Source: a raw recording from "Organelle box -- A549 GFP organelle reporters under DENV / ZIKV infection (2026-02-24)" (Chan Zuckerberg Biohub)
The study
Live A549 human lung adenocarcinoma cells, each well carrying one GFP-tagged organelle marker, were imaged in 3D every 6 h on a spinning-disk confocal, either uninfected (two wells) or infected with dengue or Zika virus.

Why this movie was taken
It is one of nine fields from dengue well C4 with the ATG101 marker; the collection allows comparison with Zika well D4 and uninfected wells A4 and B4. Nobody chose it for what it shows. Left panel: GFP-tagged ATG101, a marker for autophagosome formation sites, as a maximum projection that may not span the cells' whole depth, shown with gamma 0.7 and fixed contrast; the brightest parts can saturate. Right panel: label-free phase of the same field, one plane. 0.352 µm per pixel. Four frames, 0, 6, 12 and 18 h after the first; filming began a few hours after virus was added, dose not given. No channel reports which cells are infected. Cells can move, divide or detach unseen between frames. No correction for bleaching, drift or focus was added.

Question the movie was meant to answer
In a well given dengue virus, do the ATG101 signal, its distribution, or the cells' shape and number change over 18 h, and if so how?

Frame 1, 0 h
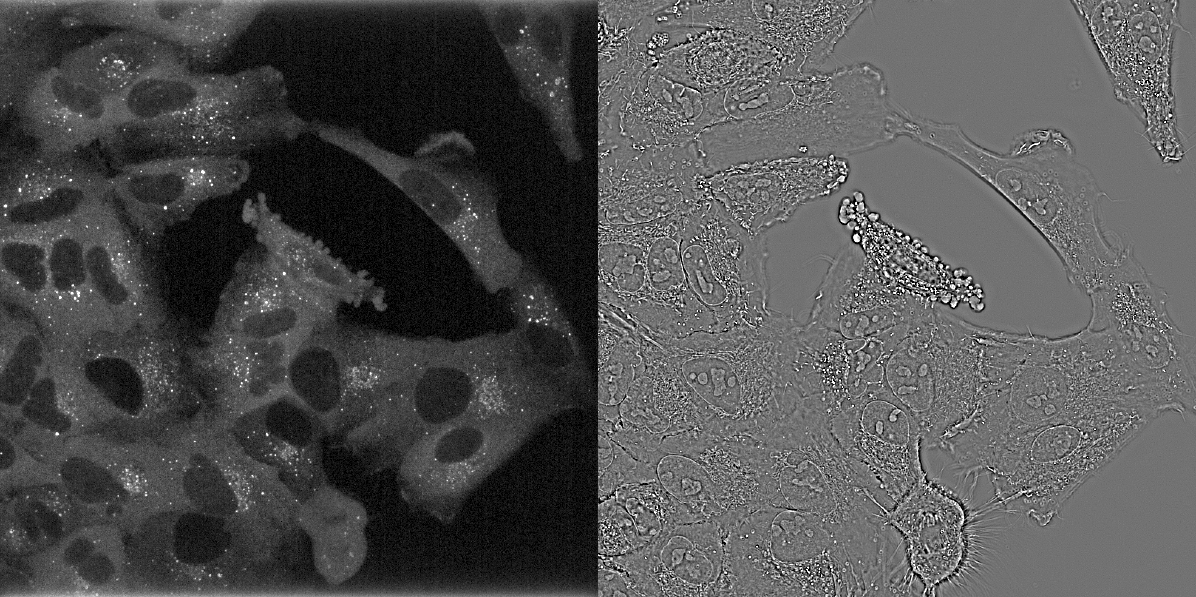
These A549 lung epithelial cells carry GFP-tagged ATG101, a subunit of the ULK1 complex with ULK1, ATG13 and FIP200. From other work, ATG101 stabilises ATG13, and the complex is mostly cytosolic until starvation or stress gathers it at ER-associated sites, where it starts an autophagosome and then disperses. Dengue replicates on remodelled ER membranes and is reported both to induce autophagy and to exploit it (PMC3185800), so the movie asks whether infection shifts ATG101 between its soluble and assembled pools, or changes the cells themselves.

Both pools are already present. Soluble ATG101 fills the cytoplasm and is weaker in the nuclei, while many cells hold bright puncta, often clustered beside the nucleus. These are probably initiation sites, although a still frame cannot show turnover, and some puncta could be tagged protein held in other compartments.

Most cells are flat and spread, with intact nuclei and nucleoli, in a sheet bordering open space. One cell at the gap blebs heavily, its blebs filled with diffuse ATG101; its nucleus is still outlined, so cortical contraction or early apoptosis are possible. Another cell has rounded in, held by retraction fibres, and is almost certainly dividing: it has no interphase nucleus, and two finger-like bands that exclude ATG101 lie about 11 µm apart, as separating chromosomes in anaphase would. Its ATG101 is diffuse with only scattered spots and no perinuclear cluster, in line with reports that ATG13 puncta are repressed in mitosis (PMC7138195). Nothing here can be assigned to dengue.

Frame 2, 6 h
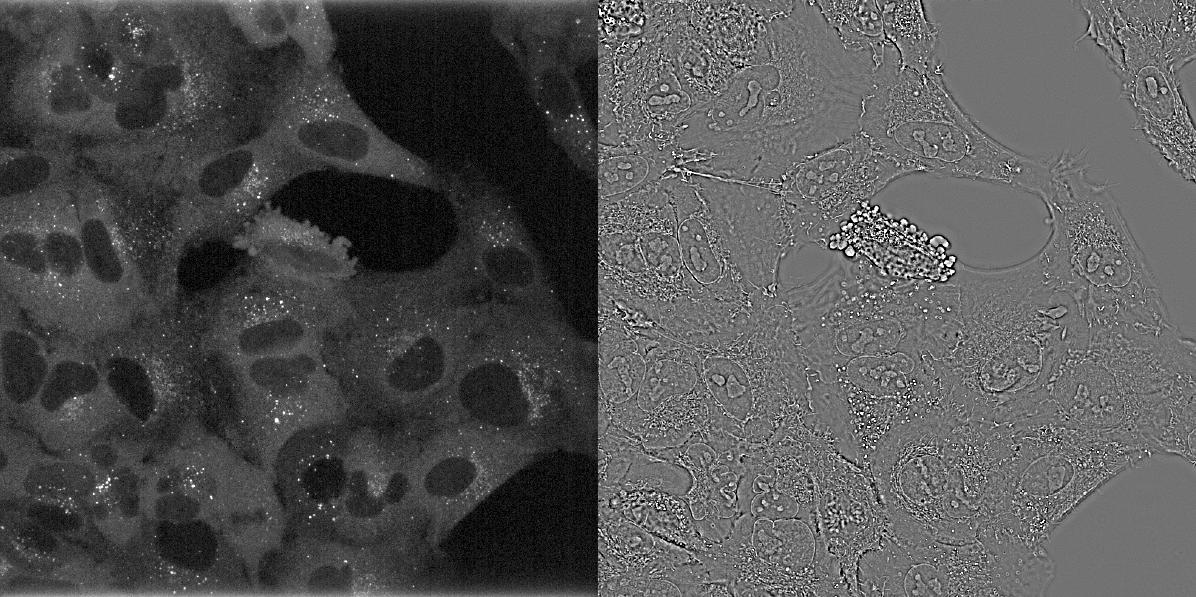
The sheet is closing its gap: over 6 h, neighbouring A549 cells spread and moved along the border, cutting the open area inside the sheet from about 3,200 to 1,400 µm² and leaving one oval opening and a smaller one beside it. Uninfected fields close in the same way, so this shows the cells remain motile and adherent rather than that dengue is acting.

The sheet is also still proliferating. The rounded cell in anaphase at 0 h has gone from its place, where spread cells now lie; its daughters have probably respread but cannot be picked out. Lower in the sheet another cell is in metaphase: it lacks a nucleus, and a single straight bar excludes ATG101 where chromosomes line up in the phase image. It too holds mostly diffuse ATG101 with no perinuclear cluster.

The blebbing cell has shortened but apparently persists, with blebs, a nucleus-like dark area and fine ATG101 puncta. Mitotic blebbing usually ends within an hour or so, and this cell keeps a nucleus, so sustained cortical contraction with weak adhesion fits better, though slow death remains possible.

ATG101 still forms clusters beside many nuclei, but bright puncta are about a fifth sparser per cell area, while cytoplasmic signal hardly falls. Uninfected fields show a similar drop over these 6 h, so it probably reflects spreading, bleaching, focus or culture conditions rather than dengue.

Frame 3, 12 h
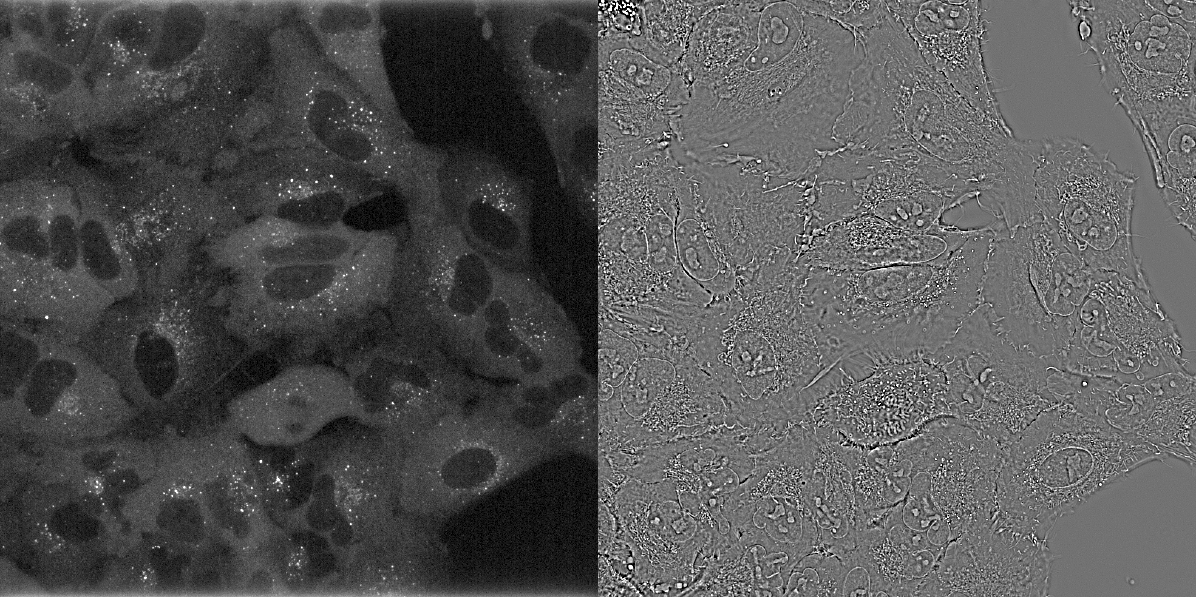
The A549 sheet has nearly sealed its internal gap: neighbouring cells have moved and spread into it, leaving one small slit, so adhesion and motility still work about half a day into filming.

The blebbing cell is no longer recognisable as such. Near its old place lies a smooth, spread cell with an elongated nucleus, relatively bright diffuse ATG101 and a fine punctate cluster beside the nucleus, much as the blebbing cell had. It has probably respread, which would make the slow death I left open less likely, although detachment and replacement could have gone unseen.

Lower in the sheet a cell is dividing. It is compact with a scalloped edge, has no interphase nucleus, and holds two small areas that exclude ATG101 about 9 µm apart, which fit chromosome sets separating in anaphase or telophase. Its soluble ATG101 is bright, probably because the rounded cell is thick, and it has scattered spots but no perinuclear cluster. This is the third mitotic cell in three time points, so cells in this well still cycle.

Elsewhere ATG101 puncta remain beside many nuclei amid soluble signal, varying from cell to cell. Bright puncta are about as dense as at 6 h, and no sheet-wide recruitment of ULK1 complexes or cell loss points to dengue.

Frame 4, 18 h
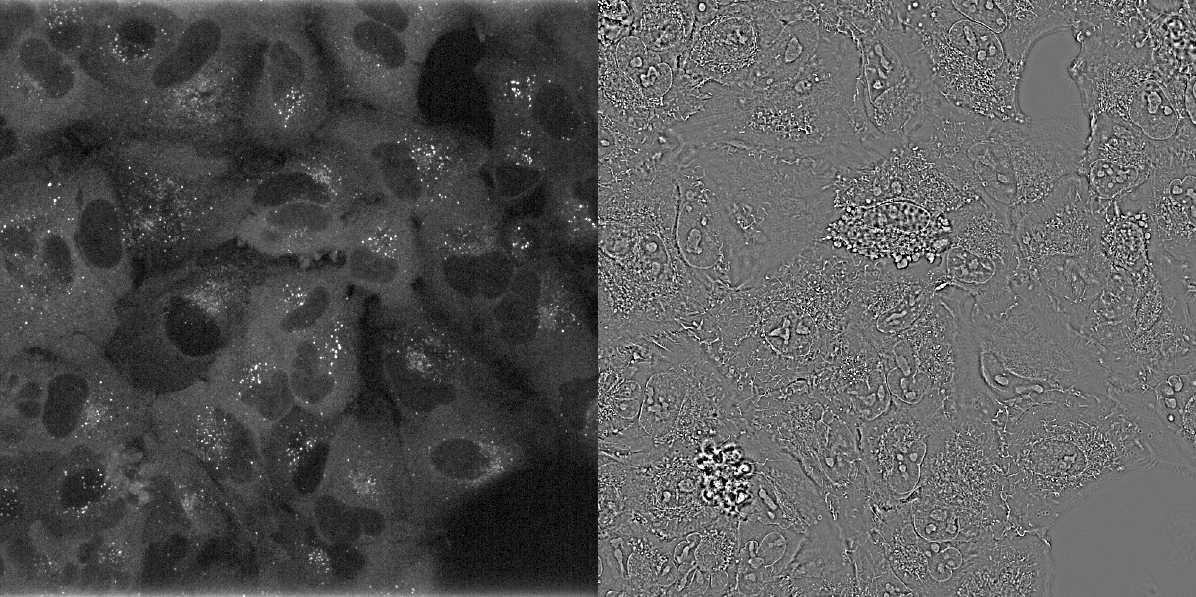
The A549 sheet keeps spreading: its small slit is sealed, and cells across the neighbouring channel have met, leaving a pocket, although the lower opening remains. Uninfected sheets fill their open space just as fast.

Near where the blebbing cell seemed to respread, a relatively bright cell is again granular, with ATG101-filled blebs along one edge and a visible nucleus. If it is the same cell, it probably alternates between cortical contraction and spreading, though early death is possible. A second, smaller cell near the former channel is also contracted and blebbed. Blebbing cells occur in uninfected wells too.

Where the cell divided at 12 h, two cells now lie with abutting nuclei and similarly bright cytoplasm, probably its daughters. Each has a coarse ATG101 cluster beside its nucleus, which the mitotic cell lacked, as expected if initiation sites re-form after division.

Lower in the sheet, a cluster of refractile round bodies with patchy ATG101, some brighter than nearby cytoplasm, resembles an apoptotic corpse. It is new here, but could have drifted in, and uninfected fields hold similar clusters.

Several cells hold coarser, brighter ATG101 puncta while others keep fine ones. Coarse puncta are more numerous than at 12 h but no more so than at 0 h, and bright puncta per cell area are unchanged, so this is cell-to-cell variation rather than a sheet-wide shift.

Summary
ATG101 belongs to the ULK1 complex, which in other work stays mostly soluble until stress gathers it at ER-associated sites to start autophagosomes. Throughout the movie these A549 cells keep both apparent states: soluble ATG101 in the cytoplasm, weaker in nuclei, and puncta often clustered beside the nucleus. Bright puncta become about a fifth sparser per cell area by 6 h (21 to 17 per 1,000 µm²) and then hold steady (16 at 18 h). Coarse puncta dip and by 18 h return to about their starting number, in some cells only.

The sheet spreads, migrates and divides. Its internal gap is broad at 0 h, divided and smaller at 6 h, a slit at 12 h and sealed at 18 h, when cells also meet across the neighbouring channel. A cell in anaphase at 0 h, one in metaphase at 6 h and one in anaphase or telophase at 12 h show continuing proliferation; the last has probable daughters at 18 h. A blebbing cell at 0 and 6 h has probably respread by 12 h, with blebs again at that site at 18 h, when a second small cell also blebs. One clear corpse-like cluster appears at 18 h; other refractile masses cut by the field's edge cannot be identified. Little death is visible.

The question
The movie answers what changes, and comparison suggests most of it is not specific to dengue. Cell-free area falls from about 25% to 5% here, and from 23–37% to 0–10% in four fields from the two uninfected wells. Bright puncta per cell area fall there too (18–21 to 12–15 per 1,000 µm²), while soluble signal changes little in either. Blebbing cells, mitoses and corpse-like clusters also occur without virus. Nuclei rise from roughly 33 to roughly 40 by hand count; division must contribute, but immigration cannot be separated from it at 6 h intervals. So this field shows no dengue-specific shift in ATG101 level, recruitment, cell shape or number. That does not exclude one: infected cells are not marked, there is one dengue well, fields may overlap, and early or sparse infection could look the same. Staining for viral protein, cell by cell, is needed.

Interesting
1. One cell blebs at 0 and 6 h, and a probably identical cell blebs again at 18 h after spreading. Reversible cortical contraction is plausible; identity is only moderately certain, and early death is possible. Imaging every few minutes with myosin and caspase reporters, with and without a ROCK inhibitor, would test it.

2. ATG101 puncta favour one side of many nuclei in every frame, but the three mitotic cells lack such clusters and the probable daughters have them. Other work reports that ATG13 puncta are repressed in mitosis through CDK1 (PMC7138195), although another group finds mitotic autophagy active (PMC7282624). Clusters may instead follow the Golgi or centrosome, which reorganise in mitosis, or be lysosomal. Co-imaging FIP200, WIPI2, Golgi, LAMP1 and DNA every minute through division would distinguish these.

3. Two nuclei toward the sheet's interior lie side by side in seemingly continuous cytoplasm from 0 to 18 h, beside a third that a sharp border separates from them in every frame. The pair may be a binucleate cell from failed cytokinesis, or two overlapping cells; I have low confidence. Clustered nuclei also occur in uninfected wells. A membrane label with 3D imaging would decide.

